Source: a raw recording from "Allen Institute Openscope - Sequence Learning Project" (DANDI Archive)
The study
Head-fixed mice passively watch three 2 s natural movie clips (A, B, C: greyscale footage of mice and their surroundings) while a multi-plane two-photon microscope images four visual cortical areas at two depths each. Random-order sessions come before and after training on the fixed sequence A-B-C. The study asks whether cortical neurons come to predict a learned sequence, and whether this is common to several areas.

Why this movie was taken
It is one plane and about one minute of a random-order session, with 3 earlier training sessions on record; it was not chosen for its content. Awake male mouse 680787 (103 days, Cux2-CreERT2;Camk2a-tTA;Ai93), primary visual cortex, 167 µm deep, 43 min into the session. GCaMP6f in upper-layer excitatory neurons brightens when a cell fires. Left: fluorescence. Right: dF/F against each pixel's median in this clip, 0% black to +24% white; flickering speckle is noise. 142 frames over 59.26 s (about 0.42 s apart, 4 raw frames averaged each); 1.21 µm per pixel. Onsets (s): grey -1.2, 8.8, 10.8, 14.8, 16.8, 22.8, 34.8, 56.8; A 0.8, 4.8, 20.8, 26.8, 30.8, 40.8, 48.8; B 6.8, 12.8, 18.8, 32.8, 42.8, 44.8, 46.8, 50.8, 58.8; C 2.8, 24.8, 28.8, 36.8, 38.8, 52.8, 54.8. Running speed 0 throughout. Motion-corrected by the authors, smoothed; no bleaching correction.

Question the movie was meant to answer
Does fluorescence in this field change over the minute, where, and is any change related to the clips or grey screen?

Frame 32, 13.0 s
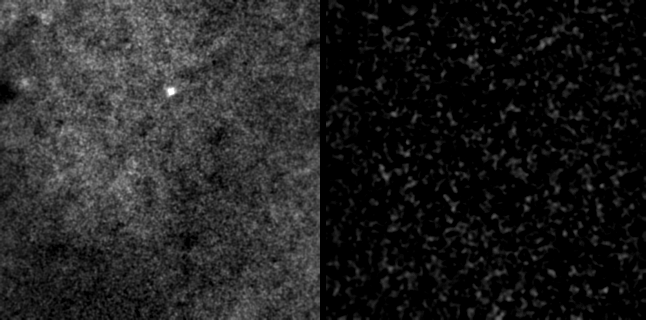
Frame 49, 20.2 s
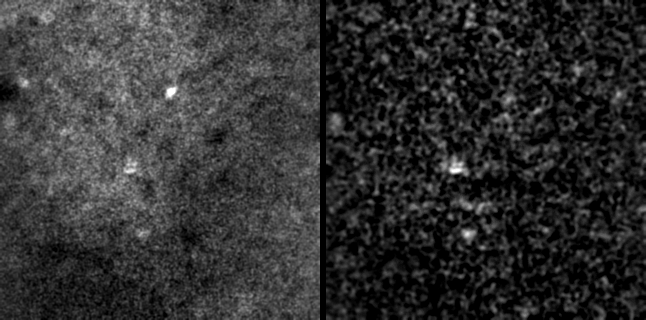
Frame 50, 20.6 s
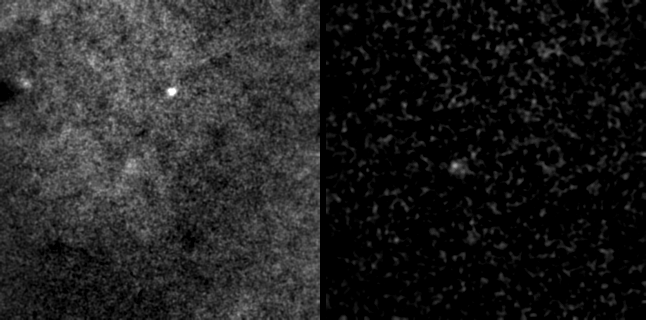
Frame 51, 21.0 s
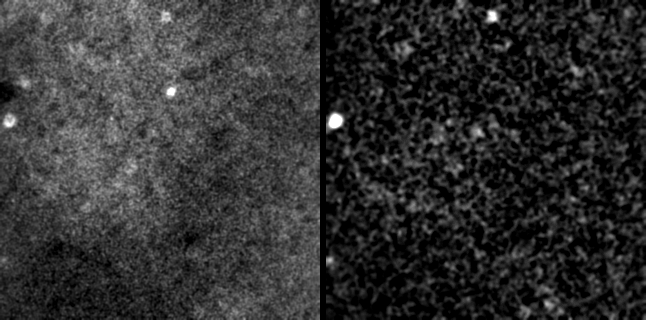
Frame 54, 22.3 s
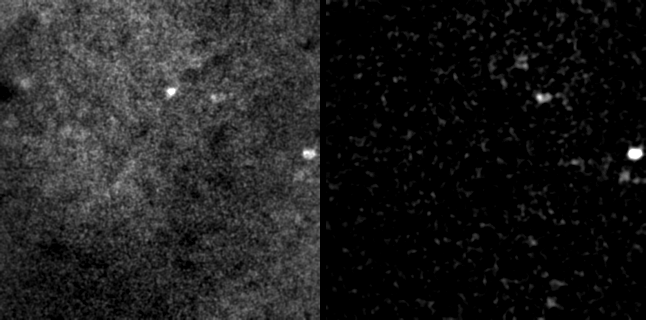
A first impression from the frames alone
One cell fires late in clip B, either clearly or not at all. Seen: the cell brightens 1.3-1.6 s into six of eight Bs (8.4, 14.3, 20.2, 44.1, 46.2, 52.1 s) and is near baseline in two (about 34 and 48 s). It is dark early in each B. Known: layer 2/3 cells can answer repeated movies with brief, well-timed but unreliable episodes. Inference: one late B feature drives it, with a gate that can cancel the response. By clip order it fired in three of four Bs after A, two of two after grey and one of two after B, so nothing here points to a learned A-to-B effect.

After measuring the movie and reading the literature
One V1 cell answers late in clip B
In one minute of recording, a spot the size of one nerve cell in mouse visual cortex brightened late in six of eight showings of movie clip B, with variable strength, and weakly late in four of seven showings of clip C; such variable, well-timed responses are already known.

What is missing comes first. The whole-session trace, eye data and clip frames are not available, so neither the visual cause nor the reason for the misses can be tested. The claim is about one spot in one minute.

The spot brightens late in six of eight complete B clips, 1.32-1.61 s after onset, with peaks of 11.9-26.1% against 2.9% noise; the other two Bs reach 3.2 and 2.4%. It is compact and local, and motion, duplicated frames and global brightness do not explain it. Its B contrast exceeds a field-wide shuffle. Of two held-out selections, one picks this cell and predicts the other half; the other picks a one-off event elsewhere.

Two parts of the first reading change. The cell is not exclusive to B: late C gives 5.7-10.4% on four of seven presentations, while A and grey stay at or below 3.9%. A neighbour may contribute, because the upper and lower parts of the spot differ in C and in their trend over the minute. Second, 'clearly or not at all' is not shown. Trial gains run from 0.11 to 1.43. The gap between low and high trials is likely under a simulated gate (0.85) and under graded models (0.46-0.82), so eight trials cannot decide. The misses retain about 2% at the cell.

Averaging four frames changes peak sizes but does not produce the misses. A lapse of the whole field is contradicted at 32.8 s, where two other spots fire late in the same B. At 46.8 s it remains open: one other spot fires, but a second late-B spot is silent too. Clip order gives no sign of a learned A-to-B effect, with almost no power.

The same field was found in two other sessions of this mouse. Neither has the strong response at the matched place (0 of 2), although the same measure finds another late-B spot in both. Focus differs by several micrometres, so this could be a different optical section or a changed response.

The record does not report this cell, and no source paper was found. The nearest known work, PMC8397750, already describes V1 layer 2/3 neurons answering natural movies in brief, well-timed, stochastic episodes with variable gain. Only the individual example is new. Most likely this is ordinary variable movie coding, about 80%.

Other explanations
1. Cell-specific all-or-none gate: about 10%. The two of eight low trials fit a gate (gap P=0.85) but also graded firing (0.46-0.82). Against: four intermediate C responses; pooled misses slightly above zero.
2. Lapse of state or gaze behind at least one miss: about 20%, can coexist with the main explanation. A lapse of the whole field is contradicted at 32.8 s, where two other spots reach 10.2 and 24.3%; at 46.8 s one other spot reaches 20.4% at 1.1 s, but the second late-B spot is also silent (3.2%), so a lapse at 46.8 s remains open. No eye data.
3. Two adjacent sources in one ROI: about 25% for a partial contribution (raised). Upper and lower parts both show the six hits and two low trials, but differ in trend and in C.
4. Learned A-to-B effect: under 3%, effectively untestable. Hits 3/4 after A, 2/2 after grey, 1/2 after B; Fisher p=1.
5. Motion, neuropil, brightness or noise: under 2%.
6. Averaging: four raw frames (0.42 s) blur and rescale a fast transient, so part of the hit-to-hit variation is sampling phase. It cannot make the B timing, and it does not explain the misses (46.8 s: 20.9% predicted, 2.4% seen). Projection is not involved (single plane). The one-minute excerpt limits the counts and could have caught a chance run of hits or a misleading gain trend.

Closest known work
PMC8397750 (opened), Xia et al. 2021: mouse V1 L2/3, repeated natural movie. Same: sparse, precisely timed, stochastic episodes, usually several per neuron; timing stable while gain varies. Differs: GCaMP6s, 30 trials of a repeated movie, population analysis over weeks, no random A/B/C order. Left as new: only this individual example.
PMC10619982 (passages opened): most V1 units have several movie-fields; other movie, unit recordings.
PMC10849505 (passages opened): V1 L2/3 sequence learning with gratings; omission responses, not natural clips.
PMC7018721 (abstract only): natural stills carried by sparse, variable V1 populations.

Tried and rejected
- Bimodality: test not diagnostic (gate 0.85, graded 0.46-0.82).
- Frame timing as cause of the misses: rejected for both.
- Failure of the whole field: contradicted at 32.8 s, open at 46.8 s.
- Growing gain as one cell's property: post hoc and mostly in the lower sub-region.
- Bright crescent at (134,155) as the same cell in other movies: 6-8 px off, events in A as well; treated as probably different.
- Order effect: no evidence, no power.

